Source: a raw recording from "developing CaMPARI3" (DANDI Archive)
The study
CaMPARI is a fluorescent calcium sensor that violet light converts permanently from green to red while calcium is high. It also dims reversibly when it binds calcium. To develop CaMPARI3, the authors expressed CaMPARI1 and candidate variants in mice and compared them by two-photon imaging of living visual cortex.

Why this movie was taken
It is one of many recordings for that comparison. Mouse phpV13-4 (P60) expresses CaMPARI1 variant 13 from a PHP.N-capsid virus injected retro-orbitally. Imaging was at 950 nm, 80 µm deep by the recording's name, during visual stimulation whose type and timing are not stored. Left: fluorescence; active neurons get darker. Right: same area, the fall below each pixel's 85th percentile in this clip, in noise units, from 1 (black) to 21 (white); dimming is white. Clip time 0 to 59.6 s, 150 frames, 0.4 s apart, each averaging 12 raw frames, smoothed in space and time. It is an excerpt (raw frames 4696-6495 of 9640) and a 172x172 px crop, enlarged 2-fold, placed using the authors' traces, so not a random sample. Scale not recorded. Motion and bleaching are uncorrected; mottle is noise, and movement, stray light or vessel shadows can also show.

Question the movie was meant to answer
Does this variant's fluorescence change during visual stimulation in living cortex, and if so where, when and for how long?

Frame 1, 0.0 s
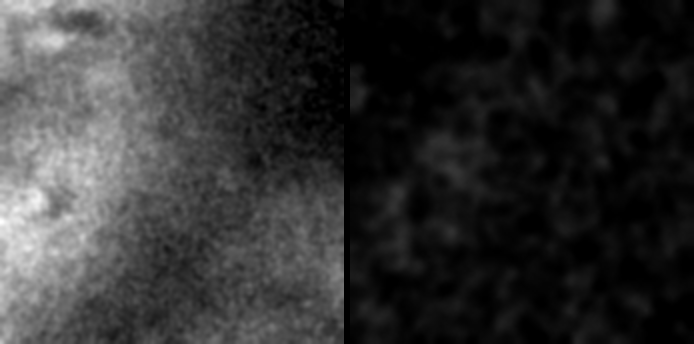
The tissue is superficial visual cortex in a living mouse, where neurons carry CaMPARI1 variant 13. At a nominal 80 µm, this is probably layer 1, which in mouse cortex is mostly neuropil: apical dendrite tufts of deeper pyramidal cells, incoming axons, and a few interneurons and glia. That fits the diffuse fluorescence here, with only a couple of small brighter structures beside dark gaps and no clearly outlined cell bodies. The broad dark zones could be weaker expression, uneven depth or shadows of surface vessels.

Spikes and synaptic input open calcium channels. Calcium then binds the sensor's calmodulin, which grips its partner peptide and dims the chromophore; as pumps and exchangers clear calcium, the green form brightens again. The experiment asks whether visually driven activity makes this reversible dip large enough to detect in vivo. Permanent photoconversion would need violet light, and none is mentioned for this clip.

The tissue starts slightly below its bright reference level. The dimming map looks nearly black because each pixel's fall is small, but averaged over the neuropil the raw fluorescence is about 4% down. The recording's 9,640 frames at 30 per second would fit forty 8 s blocks, the number needed for eight grating directions shown five times, as in earlier CaMPARI work that used 4 s gratings (PMC9871923). If each block here had a 4 s blank and then 4 s of stimulus, one stimulus would have begun about 0.5 s before the clip. A visually evoked calcium rise is therefore possible, but this timing is inferred, not stored.

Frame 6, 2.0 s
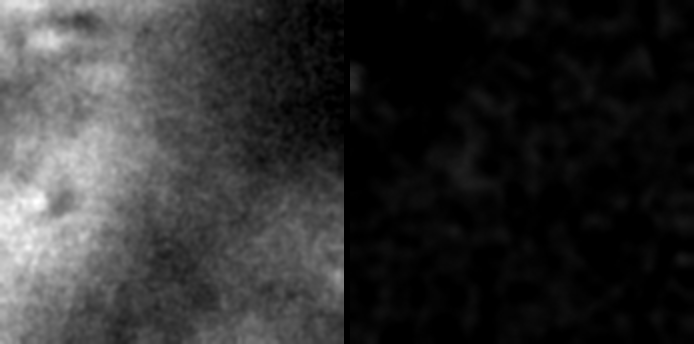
The neuropil brightens back toward its low-calcium reference level, as expected if calcium raised before the clip is being pumped out and the sensor is releasing it. Averaged over the field, raw fluorescence rises by nearly 2% in these two seconds, most of it by 0.8 s and again at 2.0 s. In the dimming map this appears as a fading of the raised patch within the brighter neuropil and of the faint mottle around it. The change is within the noise for a single pixel but not for the whole field, so it is probably the tail of a shared dip. Calcium clearance fits, although a small return of focus could brighten the tissue too.

One small weak patch persists at the lateral edge of the bright neuropil. The small bright structures and their neighbouring dark gaps also look a little crisper, although temporal smoothing has fewer frames to average at the clip's start. No single cell or process stands out as responding on its own.

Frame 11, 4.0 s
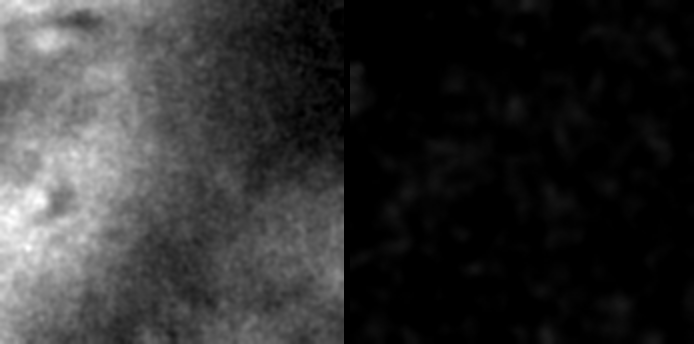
The neuropil keeps recovering toward its low-calcium reference level, interrupted by one small dip shared across the field. Raw fluorescence peaks at about 2.4 s, falls by about 1% at 3.2 to 3.6 s and is back by 4.0 s. In the map, faint patches in the bright neuropil nearly vanish by about 2.8 s, return slightly and in somewhat different places, then fade again. A brief synchronous calcium rise in many dendrites and axons could do this, but so could a slight change of focus, and the dip is too small to choose between them.

The small patch at the lateral edge of the bright neuropil also fades, mostly after 3.2 s. It could be a few processes clearing calcium, but it is too weak and too close to the crop's edge to tell that from movement. Sparse spikes in single thin processes could still go unseen, because each pixel of neuropil probably mixes many active and silent neurites.

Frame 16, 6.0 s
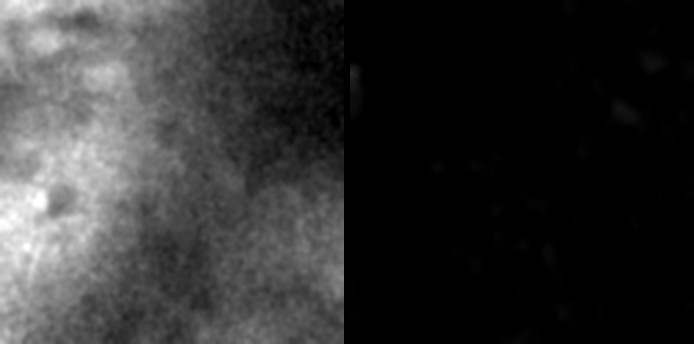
The neuropil settles even closer to its low-calcium reference level, again without a coordinated calcium rise. The faint mottle in the dimming map fades progressively from 4.0 to about 5.2 s, and by 6.0 s the bright neuropil is almost uniformly black. Raw fluorescence has risen by a further 2% and is near the top of its range in this clip, as expected if calcium entry is low, though a slow drift in focus would do the same.

The pale patch in the neuropil brightens far more than its surroundings, by about 10%. Its size and even outline would suit a cell body or a dense cluster of neurites, and calcium clearing from it would have this effect. Focus is the alternative: over the same interval the dark gap beside the small bright structure becomes rounder and better outlined. The gap could be an unlabelled cell body or a capillary in cross-section; neither can be confirmed here.

The lateral edge patch barely changes and persists as a narrow strip at the crop's border. Two weak spots that appear in the dim zone by 6.0 s are too small to call a response.

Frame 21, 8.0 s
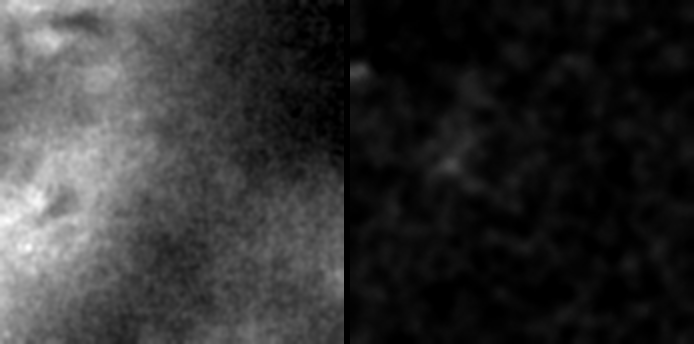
The neuropil leaves its bright reference level and dims together across the field, the first abrupt coordinated change in the clip. Raw fluorescence holds until about 6.8 s and then falls by about 4% within 1.2 s, while faint mottle appears in the map at 7.2 s and strengthens through 8.0 s. The pale patch falls about twice as far, by 9%, and a spot within the bright neuropil grows in place.

Many dendrites and axons are probably being recruited together, with calcium-bound sensor accumulating faster than it is released. The presumed 8 s blocks would put a stimulus onset near 7.5 s, so a visual response is plausible. Smoothing over time spreads the fall a little ahead of its true start.

Stray light from a display would add or remove a similar amount everywhere, whereas the bright neuropil loses much more than the dim zone. Movement is harder to exclude: the round dark gap becomes slanted and its bright neighbour softens, which could be a slight change of depth, although the neuropil pattern as a whole does not shift sideways. Vessel dilation absorbing light is another possibility.

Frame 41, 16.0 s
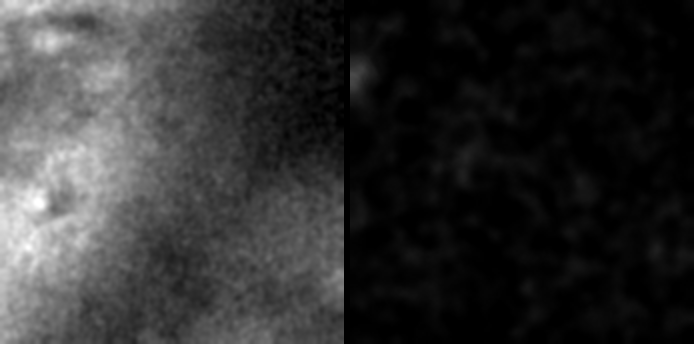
The neuropil recovers within about 2 s and then dims again, 8 s after the previous onset. Raw fluorescence is back near its reference by 10.4 s, dips about 1% at 11.2 s, and falls about 2% between 14.8 and 16.0 s. A repeat at this interval fits the presumed 8 s stimulus blocks. In five other recordings from the same study, one of them from this mouse, average fluorescence also tends to fall at the same point of an 8 s cycle counted from the start of each recording. Shared visual input driving calcium into many neurites is therefore the leading explanation. In other work, neuropil in mouse visual cortex answers moving gratings more reliably than nearby cell bodies (PMC5519560).

Movement explains the dips less well, because the lower gap's slant does not follow them consistently: it is also slanted at 14.8 s, while the tissue is still bright. Vessel dilation remains possible, since gratings also dim a calcium-insensitive protein in visual cortex (PMC12119086).

The pale neuropil patch dims longest. It falls with the field from 7.2 s, reaches its lowest level at 8.8 to 9.6 s when the field has largely recovered, and regains only part of its brightness by 10.8 s. A cell or neurite cluster with slower calcium clearance could do this; slight defocus could too. The lateral edge patch is strongest at 16.0 s, still against the crop's border.

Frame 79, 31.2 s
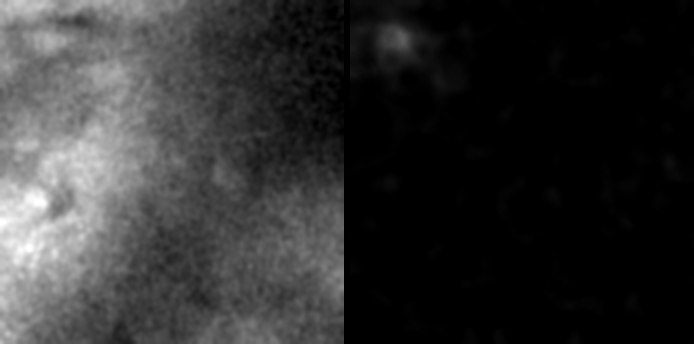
One small structure now loses fluorescence by itself, on top of the shared dips: the brighter body beside the elongated dark gap at the field's edge. Its fluorescence begins to slip at about 16 s, its dimming is already visible as a faint ring at 19.2 s, and it builds to a compact spot by 27.2 s, when raw brightness is some 12% below its early level. It then partly recovers through 30.4 s. The spot persists at 29.2 to 30.4 s while the surrounding neuropil is at its brightest so far, so the field-wide dips cannot account for it.

If this is calcium, repeated spiking in one cell or a small cluster of processes would have to keep entry ahead of clearance for over ten seconds. The ring shape, clear again at 26.4 s, could suggest cytoplasm around a nucleus. However, the fall is slow, and tissue on the far side of the gap fades by several percent over the same time, so a slow local change of depth or position is at least as likely.

Meanwhile the neuropil dips weakly at about 24 s, on the 8 s rhythm, and at about 19.6 and 27 s, roughly 4 s after the presumed onsets; responses to a stimulus ending are one possible cause. By 31.2 s a new fall is starting, led by the pale patch.

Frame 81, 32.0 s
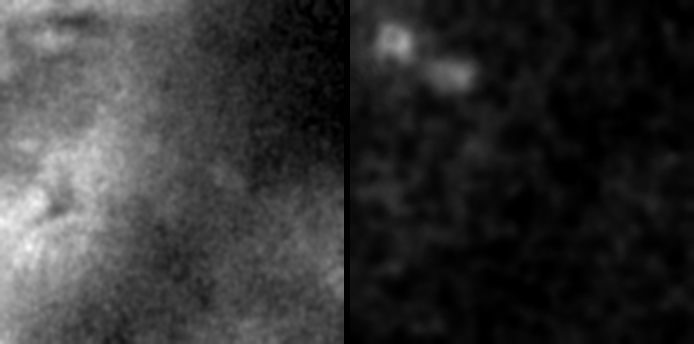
A second structure dims sharply as the whole neuropil drops, the strongest coordinated fall so far. The newcomer is the pale patch in the adjacent neuropil, which has already lost several percent by 31.2 s and is about 20% below its level at 30.4 s by 32.0 s. Over the same time the field falls by about 6%, and the body beside the elongated gap by about 8%. The onset comes 24 s after the fall near 7.5 s, in which the pale patch also dimmed more than the tissue around it, and three 8 s blocks separate the two.

This suggests that visual input raises calcium in many neurites and strongly in one cell or cluster, with calcium entering faster than it is cleared. A compact cell in a deeper recording from the same mouse also dims sharply and recovers within seconds just after one of these presumed onsets, so a reversible dip of this kind is within the sensor's reach. The body's dimming is again ring-like, weakly supporting cytoplasm around a nucleus.

Movement cannot be ruled out, since bright structures lose most signal on leaving focus. However, another pale patch farther away, in the dimmer neuropil, keeps its contrast, and the neuropil pattern neither shifts sideways nor blurs, so a general loss of focus is unlikely.

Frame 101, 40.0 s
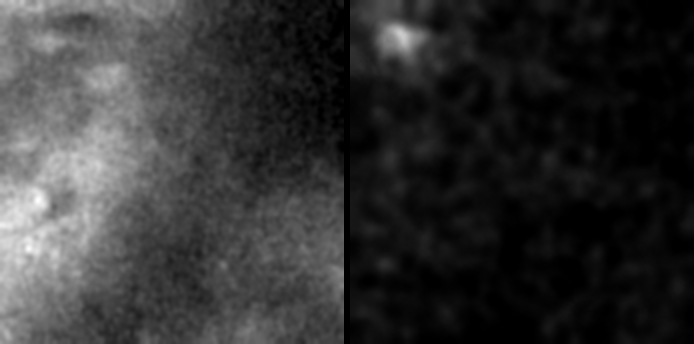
The two dimmed structures now part ways: the pale patch recovers, while the brighter body beside the elongated gap stays dim for all eight seconds. The patch reaches its lowest level at 32.4 s, is about halfway back near 34.8 s and levels off by about 37 s. A fast fall with recovery over a few seconds is what calcium entry, clearance and sensor release should produce, although returning focus could contribute, as the lower dark gap also becomes rounder.

The body does not follow. Its fluorescence holds about 16% below its early level from 33 to 39 s, and remains so at 37.2 s when nearly all other tissue is at its bright reference level. Sustained firing with prolonged calcium entry is possible. However, the loss is not confined to the body: tissue on the far side of the gap is about 11% down, the gap itself is darker, and a structure at the crop's border is slightly brighter. The spot also changes from a ring to a wedge, which weakens the idea of cytoplasm around a nucleus and favours lasting local displacement. If the gap is a vessel, a change in its width could contribute.

By 40.0 s the neuropil has dimmed again by about 4% from its 37 s level, with a trough 8 s after the last one. The timing again favours a shared, probably visual, response, although the fall is more gradual and the lower gap slants with it.

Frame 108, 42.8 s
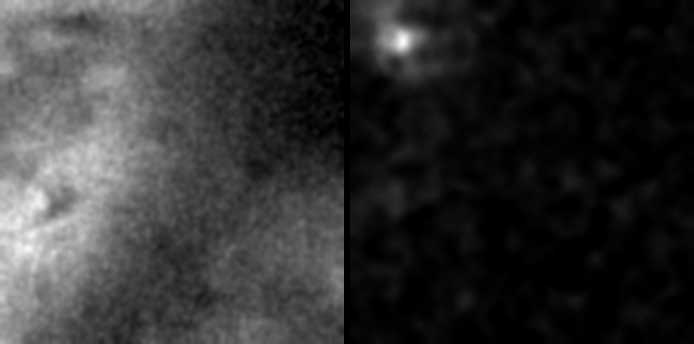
The brighter body beside the elongated gap stays dim and dips slightly further, so whatever holds its signal down has not relaxed more than 20 seconds after it first became visible. The surrounding neuropil instead returns to near its low-calcium reference level by 41.6 to 42.0 s, again separating the body's lasting loss from the field-wide fluctuations. Between 42.0 and 42.8 s the body's dimming tightens from a wedge into a compact, stronger core, while the body nearly merges with its surroundings in fluorescence.

That last step is shared: the whole field loses about 2% at the same time, and the body loses about the same fraction. It is therefore better read as another common dip on top of the lasting loss than as renewed firing in the body alone. The dip comes about 3 s after the onset at 39.5 s, so it could be a response to a stimulus ending, if stimuli last about 4 s. Weak curved bands of dimming around the core and the slanted lower gap leave a small movement possible as well. The long-lasting dip is still unexplained: sustained calcium or lasting displacement of the body would both fit.

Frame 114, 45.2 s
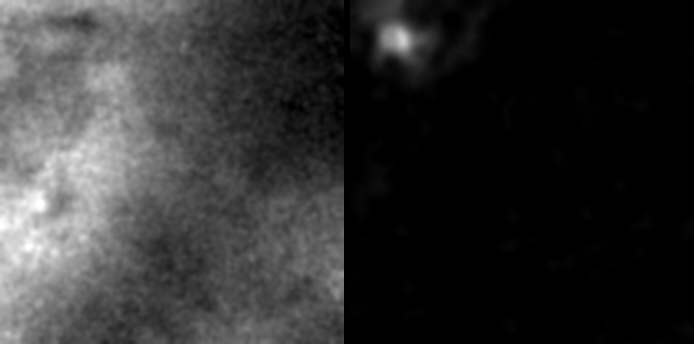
The body beside the elongated gap stays dim while the rest of the neuropil returns to its low-calcium reference level. The field brightens by about 3% from 42.8 s, and the faint mottle is nearly gone by 44.4 to 45.2 s. Recovery within 2 s could be calcium leaving many neurites together. The lower dark gap becomes rounder over the same interval, so a small shift in brain position that reversed would also fit this particular dip.

The body regains only one or two percent, about what the shared recovery would give it, and so remains nearly a fifth below its early brightness. Its core stays strong in the map through 44.4 s and weakens modestly by 45.2 s, as the dimming becomes broader and more even, with weak arms around an undimmed notch. The arms could be processes of the same cell. Equally, they could be edges of a displaced structure or a neighbouring vessel changing width. The body has not recovered, so its long dip still does not separate calcium from lasting displacement.

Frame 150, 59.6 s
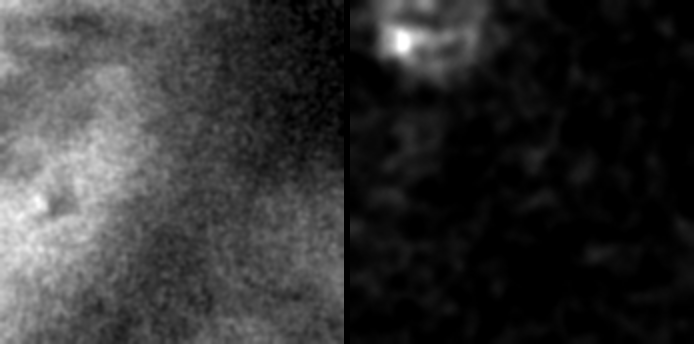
The body beside the elongated gap never recovers: its dip, first visible at about 19 s, has now lasted some 40 s. It deepens near 48 s, regains a few percent by 53.6 s and sinks again, ending about a fifth below its early brightness and only about 1% lower than at 48 s. Dimming also spreads into the adjoining tissue, where weak arms become a loop around an undimmed centre by 54.4 s and a stronger set of curved bands by 59.6 s. I now doubt that the arms are cell processes, because the loss reaches tissue on both sides of the gap, while a structure at the crop's border has become about a tenth brighter. Neighbouring gains and losses are what slowly shifting tissue would give, perhaps around a vessel changing width. Continued firing in one cell, or uniform bleaching, would not explain the brightening.

The wider neuropil keeps its rhythm. It dims by about 4% at 47.6 to 49 s and by almost 3% at 56 s, again at the 8 s spacing, and recovers each time within two to three seconds. A further dip of about 3% at 58.8 s, roughly 3 s after the last onset, could follow a stimulus ending, though the lower gap becomes angular and less smoothing at the clip's end adds noise. The repeated shared dips are therefore the better candidate for a visual response, and the long local loss the weaker one.

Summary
Neurons expressing CaMPARI1 variant 13 should dim when spikes and synaptic input let calcium in, and brighten again as pumps clear it. The neuropil here does this repeatedly and together. Raw fluorescence across the field falls by about 1 to 5% near 8, 16, 24, 32, 40, 48 and 56 s, usually within about a second, and largely recovers within two to four seconds. The clip also starts in such a dip. Smaller or less regular dips come 3 to 4 s later, clearest near 19.6, 27, 43 and 59 s.

Two structures stand out. A pale patch loses about 20% of its raw brightness from about 31 s, is lowest at 32.4 s and recovers by 37 s; it also dimmed more than the field near 8 to 10 s. The bright body beside the elongated gap instead fades slowly from about 16 s, steps down near 31.5 s and ends about a fifth below its early brightness. That loss extends to tissue on both sides of the gap, while a structure at the crop's border brightens by about a tenth.

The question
The movie answers this partly. Fluorescence does change, and the field-wide dips are probably visual responses. Their 8 s spacing fits the recording's length if it held forty blocks, as eight grating directions shown five times would need (PMC9871923). Five other recordings from the study, one from the same mouse, also tend to dim at the same point of an 8 s cycle counted from their own starts, an alignment expected by chance less than once in a thousand. Stimulus timing is still inferred, not stored.

The dips scale with tissue brightness, so added stray light does not explain them, and the tissue pattern neither shifts sideways nor blurs measurably. The movie cannot exclude small depth changes or blood absorbing light; gratings dim even a calcium-insensitive protein in visual cortex (PMC12119086). The body's loss, lasting some 40 s, is not a demonstrable visual response. One excerpt chosen from the authors' traces cannot show how often single structures respond or rank this variant.

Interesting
1. The neuropil dims on an 8 s rhythm. Visual input reaching many dendrites and axons would do this, and elsewhere visual-cortex neuropil answers gratings more reliably than cell bodies (PMC5519560). I am fairly confident of the rhythm and moderately confident that calcium causes it. Stored stimulus times and a co-expressed calcium-insensitive red protein would test it.

2. The pale patch dims quickly and recovers over about 5 s. A compact cell deeper in the same mouse also dims and recovers within seconds after one presumed onset. A cell answering only some stimuli could explain why the patch responds strongly to few of them, but focus could contribute. Repeating known directions would test it.

3. The body fades while a nearby structure brightens, and the fading becomes curved bands around undimmed tissue. Tissue drifting slowly, perhaps around a vessel, is more likely than calcium held high for 40 s; I am moderately confident of this. Labelling plasma, fast z-stacks and checking for later recovery would separate them.

